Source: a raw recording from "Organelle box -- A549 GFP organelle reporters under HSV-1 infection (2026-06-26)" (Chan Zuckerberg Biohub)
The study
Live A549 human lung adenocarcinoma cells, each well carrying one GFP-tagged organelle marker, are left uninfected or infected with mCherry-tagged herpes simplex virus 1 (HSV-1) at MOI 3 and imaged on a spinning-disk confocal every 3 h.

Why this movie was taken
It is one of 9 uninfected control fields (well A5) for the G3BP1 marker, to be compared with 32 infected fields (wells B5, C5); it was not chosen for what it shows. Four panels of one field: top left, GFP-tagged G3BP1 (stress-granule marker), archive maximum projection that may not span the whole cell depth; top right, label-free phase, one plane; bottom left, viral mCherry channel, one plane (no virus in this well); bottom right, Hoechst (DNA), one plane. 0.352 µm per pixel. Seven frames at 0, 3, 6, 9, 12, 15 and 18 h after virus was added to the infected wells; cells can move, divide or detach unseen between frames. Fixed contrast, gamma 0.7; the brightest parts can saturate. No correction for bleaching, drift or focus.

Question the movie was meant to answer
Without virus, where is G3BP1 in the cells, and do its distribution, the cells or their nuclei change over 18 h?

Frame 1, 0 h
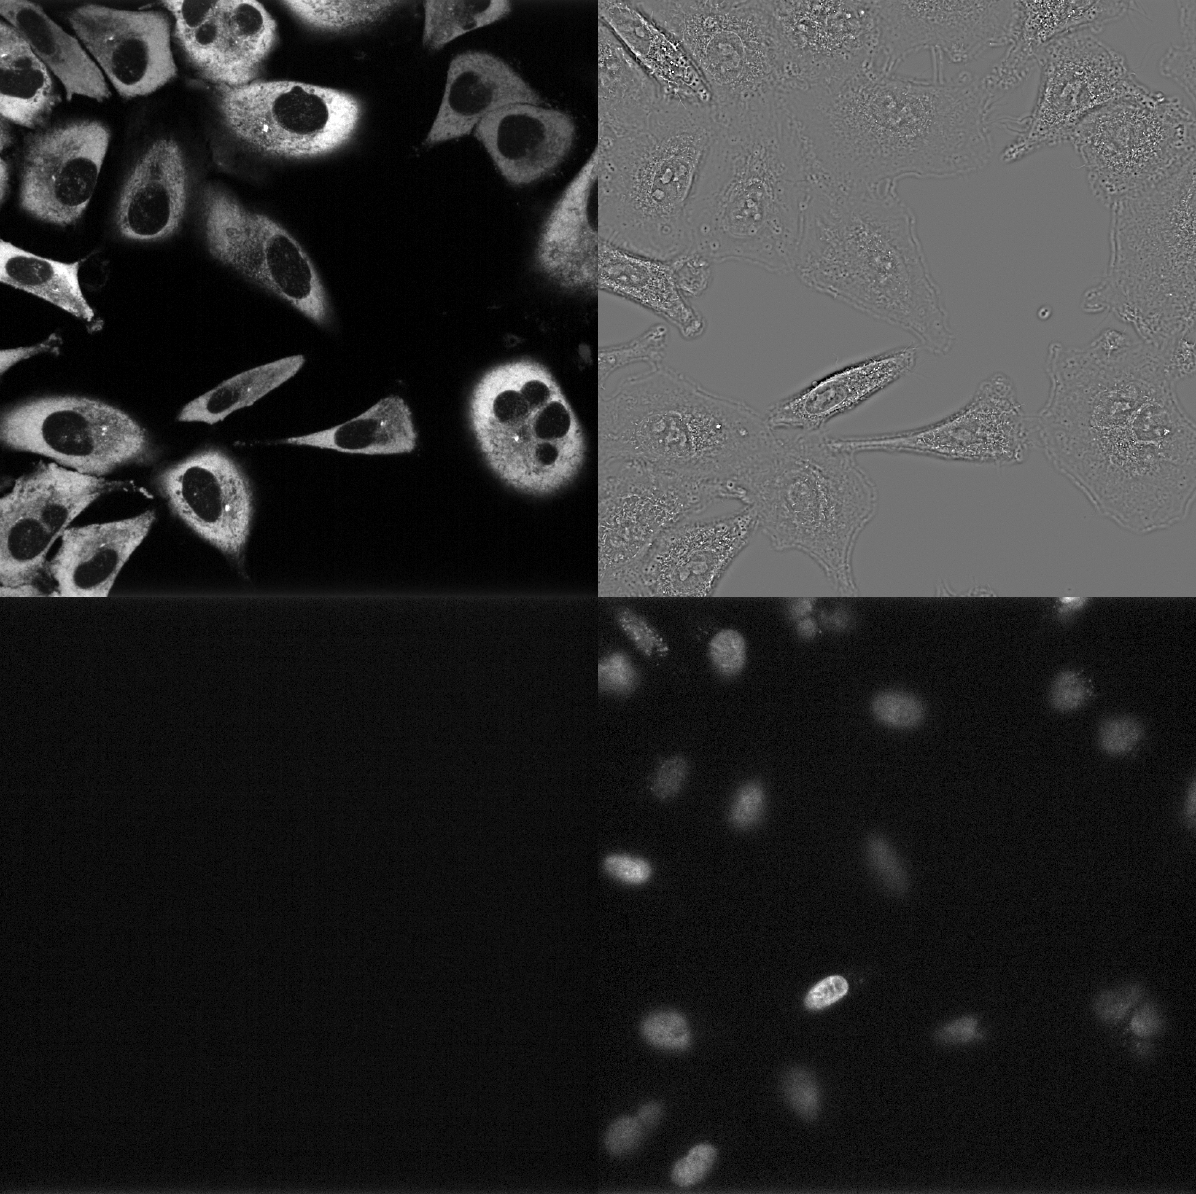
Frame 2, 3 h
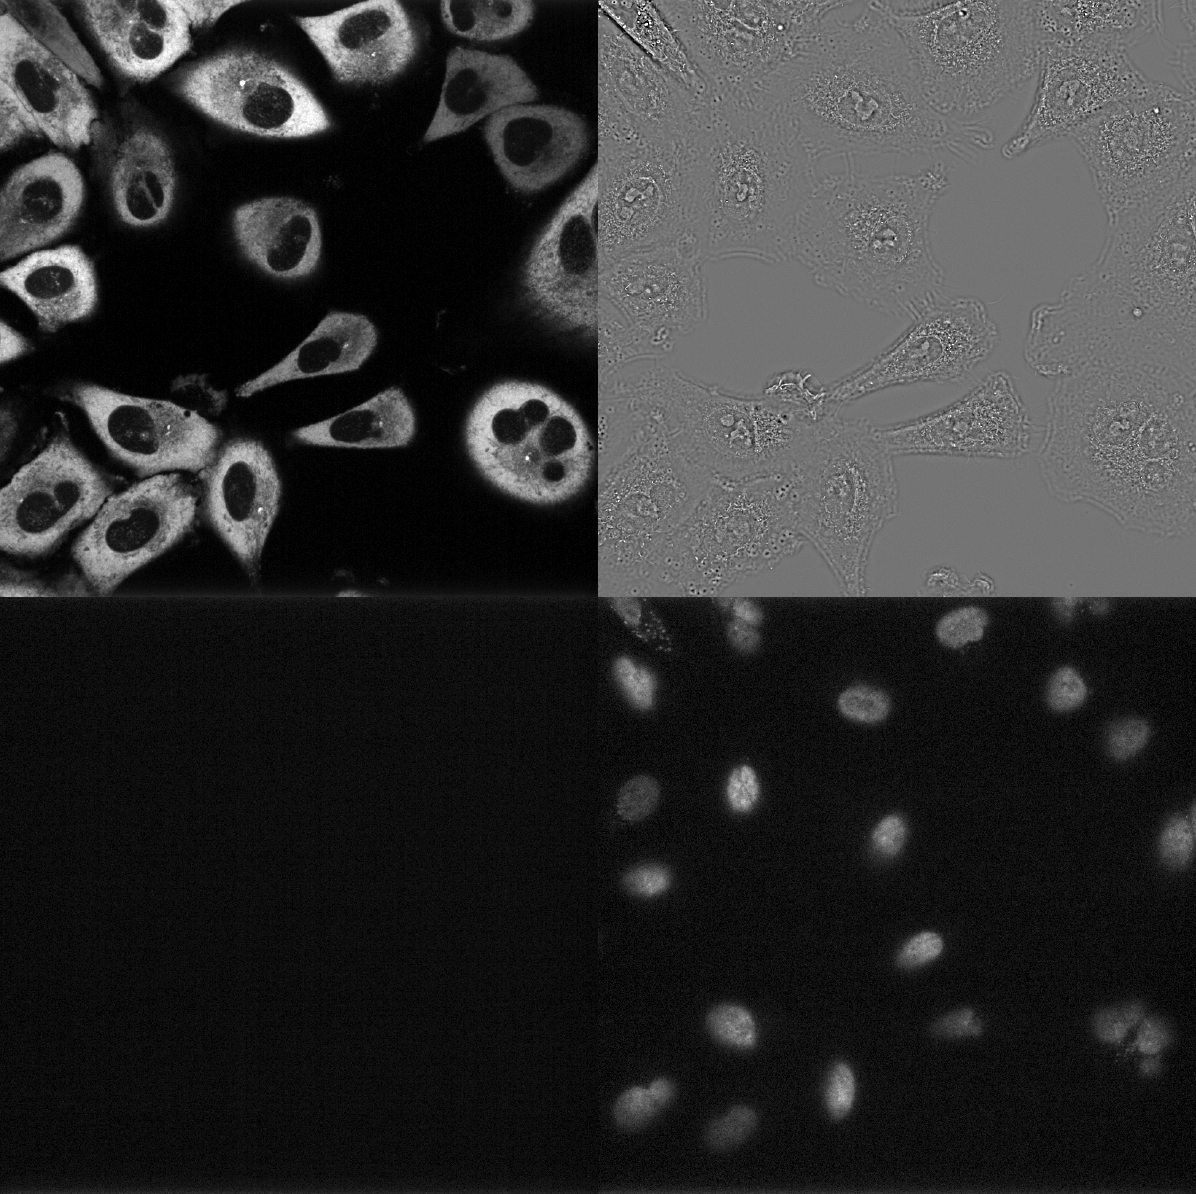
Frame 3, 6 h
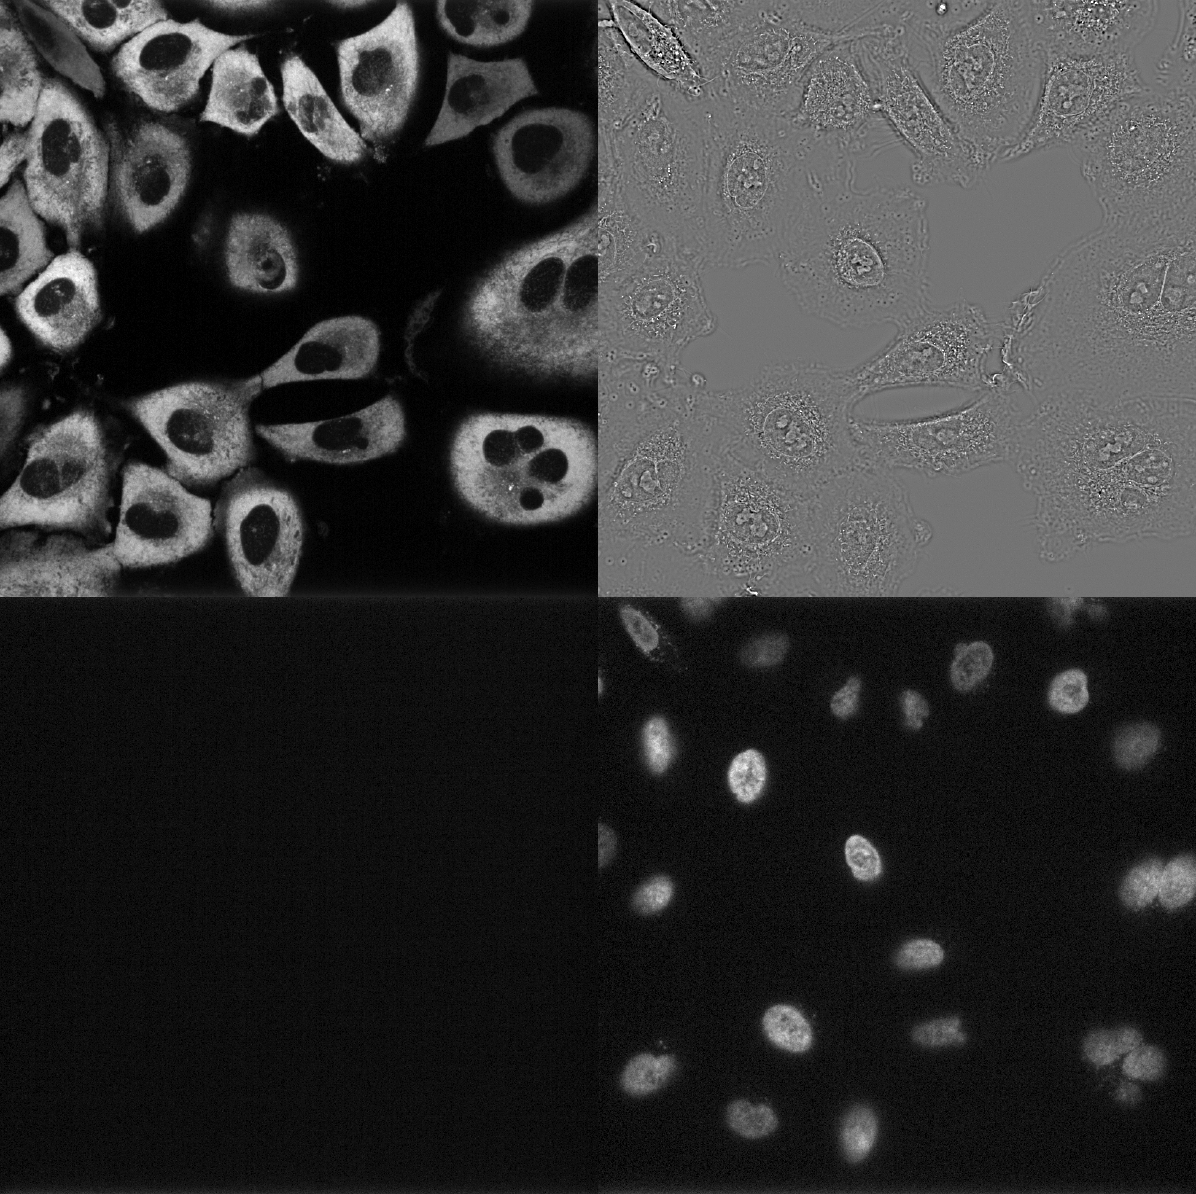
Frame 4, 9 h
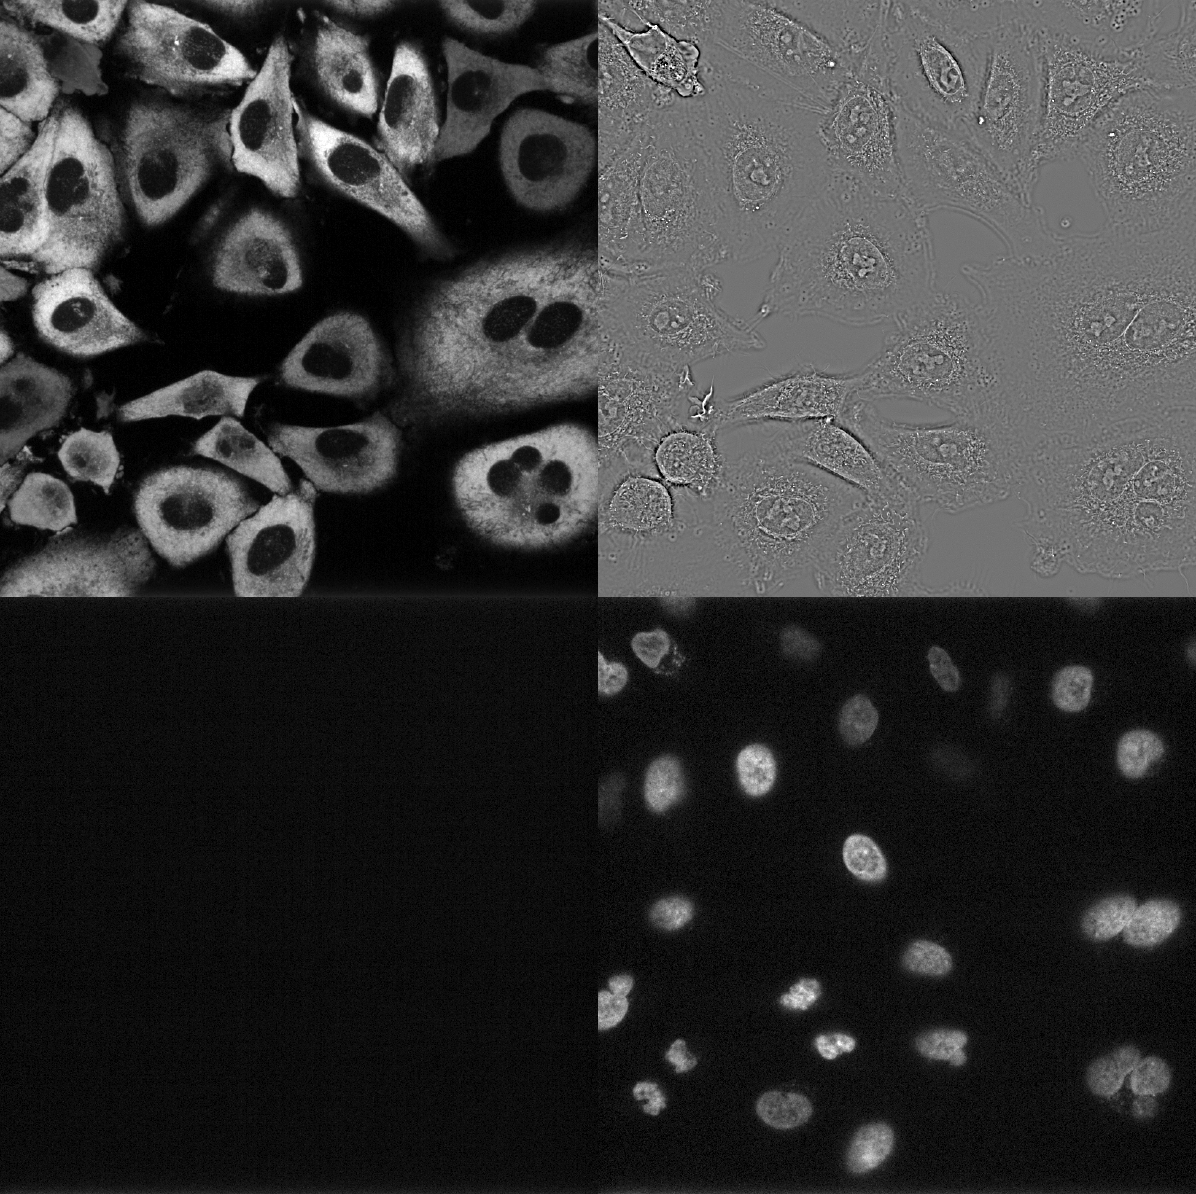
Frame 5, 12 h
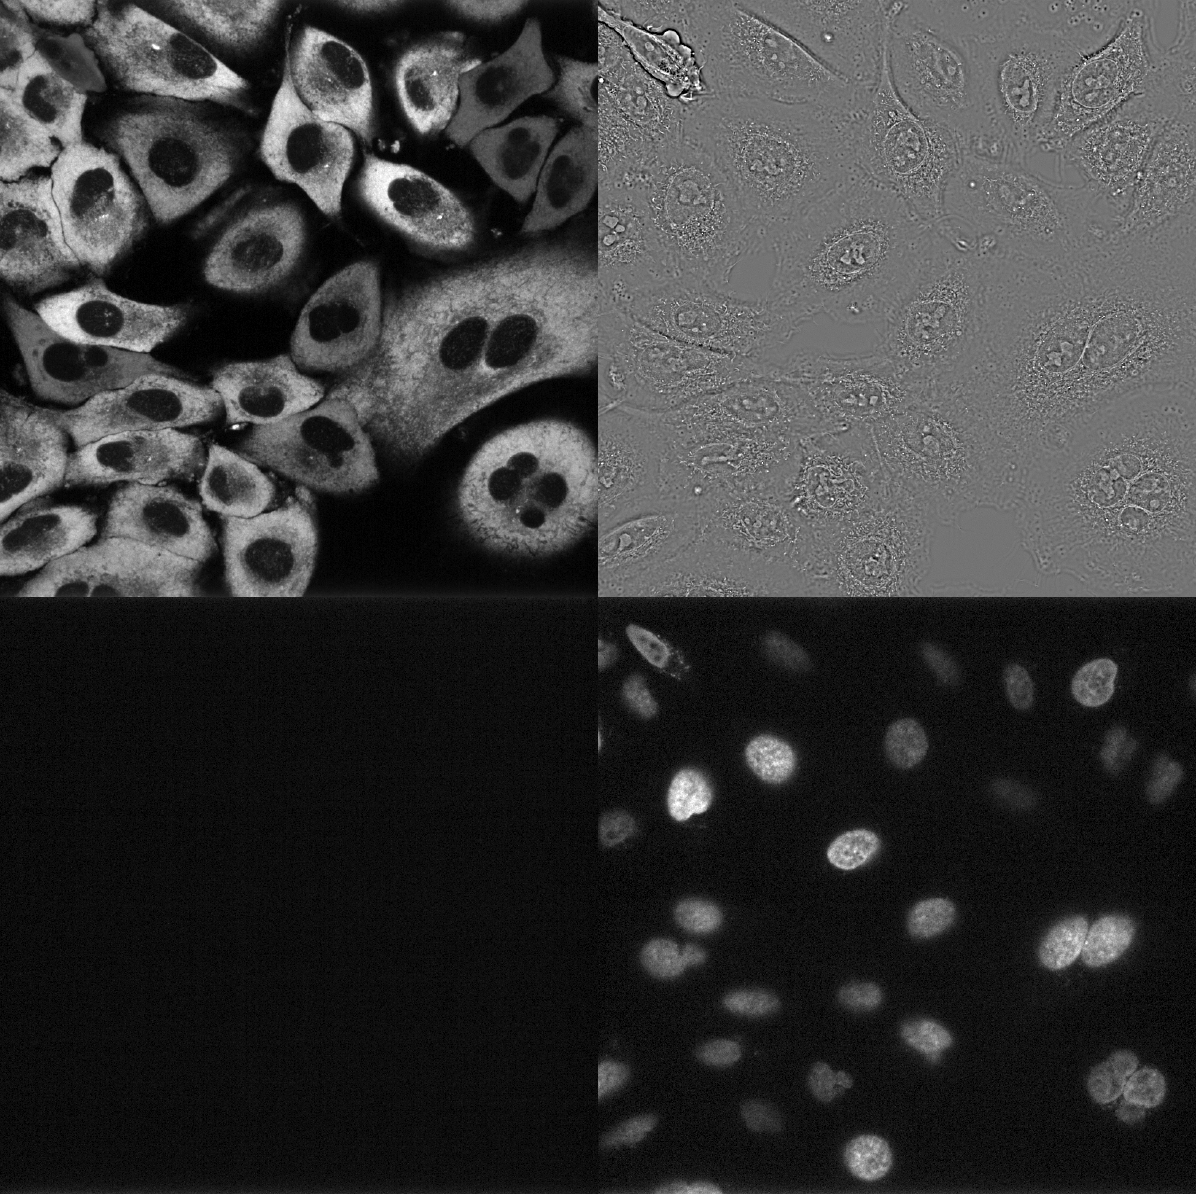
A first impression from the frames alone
A cell with a four-lobed nucleus enters mitosis and is probably replaced by two spread cells with unequal, lobed nuclei. Seen: the cell keeps about four nuclear profiles from 0 to 12 h. At 15 h it is round, with scattered condensed chromosomes, and G3BP1 fills it. At 18 h no rounded cell remains there, and two spread cells with bent or lobed nuclei lie nearby. Known: cells with abnormal or multiple nuclei can enter mitosis, often with extra centrosomes and missegregation. Inference: an untreated cell with an abnormal nucleus is still cycling and may pass on nuclear abnormality. The daughters' identity is probable, not proven.

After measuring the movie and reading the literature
Untreated cell with four nuclear lobes enters mitosis
One untreated lung cancer cell whose nucleus looked split into about four parts for 12 hours entered mitosis, but whether the two cells later found there are its daughters is an even guess, and their bent nuclei also follow an ordinary division in this movie.

What would prove the lineage is missing: the division fell between frames, and the position test is weak. A pair of nuclei as close and as well centred as the two 18 h candidates occurs by chance around 116 of 631 control nuclear profiles (18%). I therefore claim mitotic entry for one cell, and only even odds that both candidates are its daughters.

Seen: this large uninfected A549 cell keeps about four nuclear profiles from 0 to 12 h, in both G3BP1 and Hoechst. Their combined area at 12 h, 396 µm2, exceeds the 98th percentile (265 µm2) of 785 profiles in four control fields. At 15 h it is a 26.7 µm round cell with retraction fibres and condensed chromatin in several clumps. Projection or contrast would not produce this. Pole number is not visible, and in-plane Hoechst (331 units, against 621 for a normal metaphase) does not support extra DNA, though much may be out of plane.

At 18 h the rounded cell is gone and two spread cells lie around the site, with nuclei of 132 and 269 µm2. A metaphase cell in the same movie becomes two spread cells in 3 h, so timing is feasible. One candidate touches the field corner, and fast nuclei move 28-36 µm in 3 h. The giant binucleate neighbour also vanishes, replaced by two retracted cells, one with condensed chromatin. One resembles the 15 h mitotic cell in size and G3BP1 level, so displacement remains possible.

Of 9 large lobed or multinucleate cells picked by hand in four control movies, 2 were seen in mitosis, 3 probably divided or entered mitosis without a direct link, and 4 did not divide while followed. The secure repeat is in 1 of 3 other control movies, A_5_6. All are one well, with possible overlap; infected movies were not scored.

Inherited nuclear abnormality is not shown. The ordinary metaphase cell also gave bent or lobed daughter nuclei, and low solidity is common. Unequal projected area is not unequal DNA. Cause, centrosomes and daughter viability are untested.

No source paper exists. The nearest paper opened, PMC6721694, already reports spontaneous polyploid cancer cells dividing in two or more in untreated controls; dividing drug-induced A549 giant cells are also reported. What is left is an untreated A549 instance with an unproven outcome: real but ordinary.

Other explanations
1. A and/or B crawled in, and the mitotic cell died, detached or moved. For: the null above (18%); linked nuclear displacements have median 8.2, 90th percentile 27.9, 95th percentile 36 µm per 3 h (automatic links, not hand checked); the right edge is about 20 µm from the mitotic centre; another large cell appears at the right edge at 18 h. Against: no corpse seen at the site. About 0.25.
2. The left rounded cell at 18 h is the four-lobed cell, still mitotic and displaced about 60 µm. For: linear G3BP1 median 0.18 against 0.20 at 15 h, similar size, DNA mostly out of plane. Against: mitotic cells dim in general (A_5_6 at 6 h), and the vanished binucleate cell explains the pair more simply, although the two rounded cells differ in G3BP1 level (0.18 and 0.30), which is against their being sisters. About 0.15, part of rival 1's outcome.
3. Three or more daughters, some unrecognised or off-field. For: several-clump chromatin. About 0.2, overlaps the best explanation.
4. Mitotic slippage into one lobed cell (A or B). About 0.1.
5. Bent daughter nuclei as transmitted abnormality versus ordinary early-G1 shape: the in-movie control (1 ordinary metaphase, 2 bent or lobed daughter nuclei) makes the ordinary reading sufficient.

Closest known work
Nearest opened: PMC6721694 (passages). In MGC-803 and MCF-7, polyploid cells from mitotic slippage in unheated controls divided bipolarly in 63.6% and 80.0% and multipolarly in 27.3% and 20.0%. Same: spontaneous, untreated polyploid cancer cells dividing. Differs: cell lines, denser imaging, daughters followed. Left as new here: only the untreated A549 instance, with poorer lineage evidence.
PMC13267767 (opened, passages): 158 induced post-whole-genome-duplication HCT116 lineages; bipolar and multipolar divisions, daughters fusing into multinuclear cells.
PMC6199859 (opened, passages): staurosporine-induced A549 polyploid giant cells, some dividing by 48 h after drug removal; polynucleated giant cells reported in treated but not untreated cultures.
PMC13325660 (opened, passages): spontaneous tripolar mitosis in MCF10A, about 1-2%, viable progeny.
PMC2669054 (opened, passages): multinucleation by failed cytokinesis in myxofibrosarcoma lines.
PMC4633180 (opened, passages): nothing useful on division.
PMC3208627, PMC5355243 (not opened; abstracts): mitotic fates of tetraploid or binucleate cells.

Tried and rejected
Position of A and B as proof of lineage: matched by chance around 18% of control profiles; kept only as weak evidence.
Registration: inconsistent shifts between panels, so small drift is neither corrected nor excluded; cells were matched by neighbours.
Integrated Hoechst: 331 for the four-lobed mitotic cell, 621 (saturated) for a normal metaphase, 617 (saturated) for the bright 18 h cell. Neither supports extra DNA; one plane and saturation prevent a ploidy reading.
G3BP1 level as a lineage mark: 75th percentiles A 0.42, B 0.37, unrelated neighbour C 0.43; does not discriminate.
Solidity: A 0.89, B 0.84; about 27% and 9% of control profiles are as low or lower, so lobing is weak evidence. The shadow segmentation merges or splits some nuclei.
Not possible here: pole count, DNA per daughter, division between frames.

